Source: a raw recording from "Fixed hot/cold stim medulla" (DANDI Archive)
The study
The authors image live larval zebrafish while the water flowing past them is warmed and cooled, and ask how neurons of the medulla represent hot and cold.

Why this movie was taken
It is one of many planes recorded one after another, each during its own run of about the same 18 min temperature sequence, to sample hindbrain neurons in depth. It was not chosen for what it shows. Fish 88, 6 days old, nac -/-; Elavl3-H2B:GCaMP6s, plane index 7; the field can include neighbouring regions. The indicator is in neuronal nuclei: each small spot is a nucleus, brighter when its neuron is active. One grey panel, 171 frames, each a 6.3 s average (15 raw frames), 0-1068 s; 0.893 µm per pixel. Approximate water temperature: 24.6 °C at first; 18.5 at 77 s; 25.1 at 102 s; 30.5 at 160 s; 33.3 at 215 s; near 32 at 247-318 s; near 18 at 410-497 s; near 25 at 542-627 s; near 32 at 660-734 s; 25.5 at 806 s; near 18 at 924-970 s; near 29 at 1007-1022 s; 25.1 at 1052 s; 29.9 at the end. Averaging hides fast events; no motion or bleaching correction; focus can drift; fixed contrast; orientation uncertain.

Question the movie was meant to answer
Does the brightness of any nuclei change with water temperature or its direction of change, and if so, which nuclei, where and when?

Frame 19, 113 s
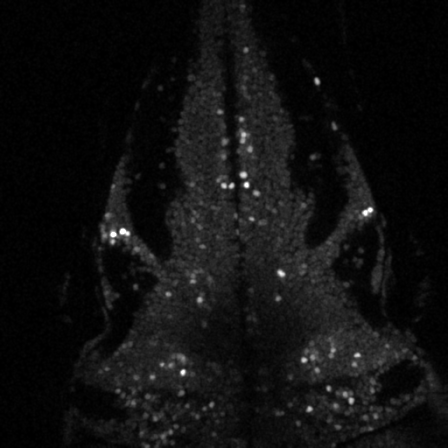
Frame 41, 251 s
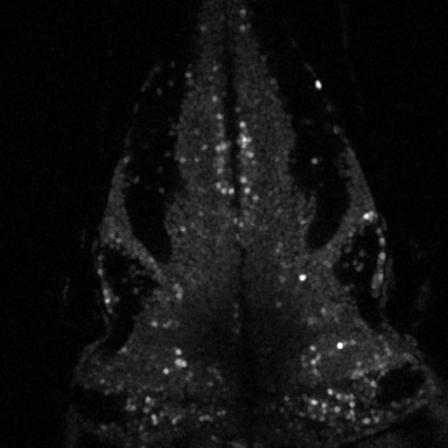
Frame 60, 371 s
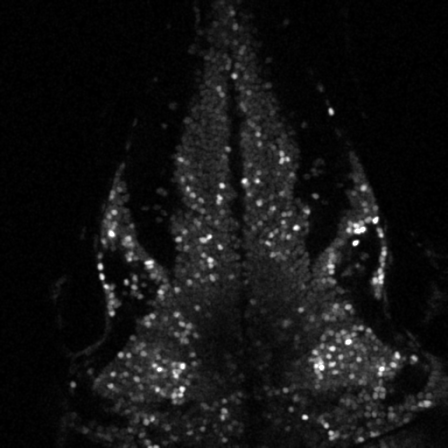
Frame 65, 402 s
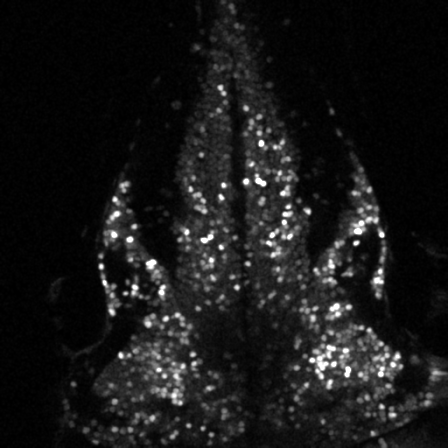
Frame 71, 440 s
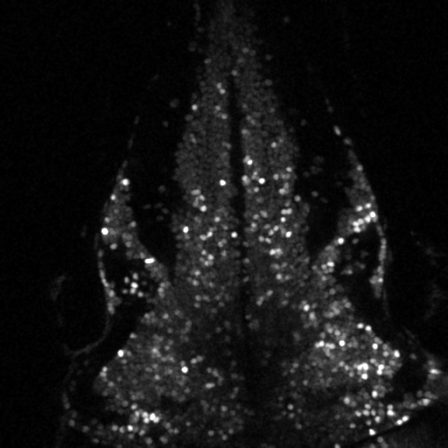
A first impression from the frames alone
A sparse, roughly mirror-image set of rostral medullary nuclei re-lights after all three rewarmings from cold. Seen: one nucleus on the brighter side and one on the other side, with weaker partners, stand out against quiet surroundings at 113-119 s, 547-553 s and 993-1011 s, at nearly the same places each time. They are weak or absent by 578-635 s in neutral water and do not stand out in the cold. The notes mention such cells separately at 113 and 993 s but do not link them across the three events. Inference: they may be a small, re-identifiable bilateral type driven by warming from cold or released from cold inhibition, separate from the wing cluster and outlasting the bursts at 540 and 999 s. Caution: the hindbrain slides at each rewarming, which could bring the same cells into focus.

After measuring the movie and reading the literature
Hindbrain cells flash as cold water warms
In one young zebrafish, a few nerve cells in the hindbrain (two in this recording, about four more in neighbouring layers) lit up in all three rewarmings from cold water (about 18 °C); most responded less when warming began from mild water, and tissue sliding explains only part of this.

First, what could not be tested: whether the cells are silent in the cold (the tissue then lies at another depth), whether swimming drives them (not recorded), and whether the same site exists in another fish (fields not matched). The mirror arrangement was not tested statistically.

What is seen is narrower than the original claim. Each time water around this larva is warmed back from about 18 °C, two of five nuclei I traced in plane 7 brighten in 3 of 3 rewarmings and are brighter than in other frames at the same position. L1, on the left, peaks at 107, 528 and 1005 s; R1, on the right, at 107, 546 and 992 s. Eight spots recur in the same registered place in all three events, against 0.05 by chance, but six of the eight also light in other windows, so this shows re-identification only.

The tissue slides 5-11 pixels at every warming. In frames matched for position and nuclear texture, L1 is 431 after cold and 68 otherwise; R1 is 420 and 98. Warming from 25 to 32 °C brings the tissue to the same place, yet L1 is 31-46 and R1 75-141. Displacement alone is therefore unlikely.

The same fish's plane 8, a separate run, shows a cell at R1's place with 589 against 53 in matched frames. Plane 5 has three cells with this timing, though their highest other frames exceed their after-cold medians. Fish 85 has cells with this timing elsewhere; fish 91 has almost none.

Several results count against a tidy specific type. Warming from 24 to 30.5 °C gives partial responses in L1 and strong ones in R1. R2 is not specific, L0 lights at nearly every warming, and the brightest left nucleus at 553 s is a different cell. In a strict whole-field screen only L1 of the named cells passes in plane 7, where 12 cells pass at the rewarmings and 14 when the windows are moved 8 frames earlier. Distant shifts usually give 0-2. The screen also finds cells in the lateral wing, so the response is not confined to the medial site.

Cause is open: an upward-crossed temperature band, rebound from cold inhibition, and warming relative to an adapted cold state all fit. L1 and the cells in planes 8 and 5 peak at 528 s, before the field-wide burst at 540 s, but plane-7 R1 peaks after it. Averaging over 6.3 s can mix motion and activity, and blurs onset order.

The source paper was not found. The nearest text opened, PMC11105118, says fast-adapting temperature signals are computed centrally in zebrafish. What remains as new is a dependence on starting from cold in a few cells of one fish.

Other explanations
1) Focus/displacement only (about 15%). For: motion follows every warming; L0 lights at nearly every displacement peak. Against: L1 and R1 stay dim in matched frames of the 25-32 °C warming; plane 8 separates most cleanly (589 vs 53, max 270).
2) Motor or arousal cells (about 25% as identity). For: field-wide bursts with blur at 540 and 999 s; plane-7 R1 peaks at 546 s, after the burst. Against: L1, plane-8 R1 and the plane-5 cells peak at 528 s, before it; no such burst at 107 s. Swimming was not recorded.
3) Warming-rate (ON) cells without dependence on history. For: responses to the 24-30.5 °C step, L2's 430 at 653 s, about 245 in plane-8 R1 in the 25-32 °C warming. Against: that warming is faster than the second rewarming yet weaker in L1, R1 and plane-8 R1.
4) Response to an upward-crossed temperature band, rebound from cold inhibition, or warming relative to a cold-adapted state: not separable here.
5) Different nuclei each time: unlikely for L1/R1, true of the bright left cell at 553 s.
6) Processing: each frame is a 6.3 s average of one plane (no projection, no excerpt). Averaging can mix motion with activity (frames 87, 160) and blur onset order; 8-bit clipping may flatten the highest peaks. Bleaching cannot make a signal that recurs in the last event.

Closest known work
Nearest opened: PMC11105118 (passages), a review stating that zebrafish sensory neurons for innocuous temperature do not adapt over tens of seconds, that fast-adapting features are computed later, and that major thermoregulatory computations seem confined to the brainstem. Same: transient temperature-change signals arising centrally in zebrafish. Left as new: the same few cells recurring at each warming from cold and responding less to warming from 25 °C, at a given rostral medullary site, in one fish.
PMC9946826 (opened in passages): cooling and warming responses in mouse cortex from an adapted 32 °C; differs in species and region, and nothing on return from cold in the passages read.
PMC10624821 (not opened, abstract): Drosophila ON transients independent of direction and absolute temperature.

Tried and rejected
Whole-tile registration jumped on some frames, so each cell was re-registered with bright pixels masked. R2 and L0 were rejected as rewarming-specific. Triple-coincidence counts in fish 91, fish 85 and fish 88 plane 0 (14, 11, 4) were not taken as support, because most of those spots were also lit in other windows. A first whole-field screen gave no output and was rerun smaller. In fish 91 that screen gives 1 cell at the rewarmings but 15 and 14 at shifts of -8 and +4 frames; in plane 5 the +4 shift gives 14 against 8. These were not followed up. Most screened cells were not inspected individually. Mirror symmetry was not tested statistically: L2-R1 differ by 8 px in height, L1-R2 by 1 px, but R2 is not specific. Not possible here: cold-state test at the cells' own depth, swim correlation, anatomical matching across fish.

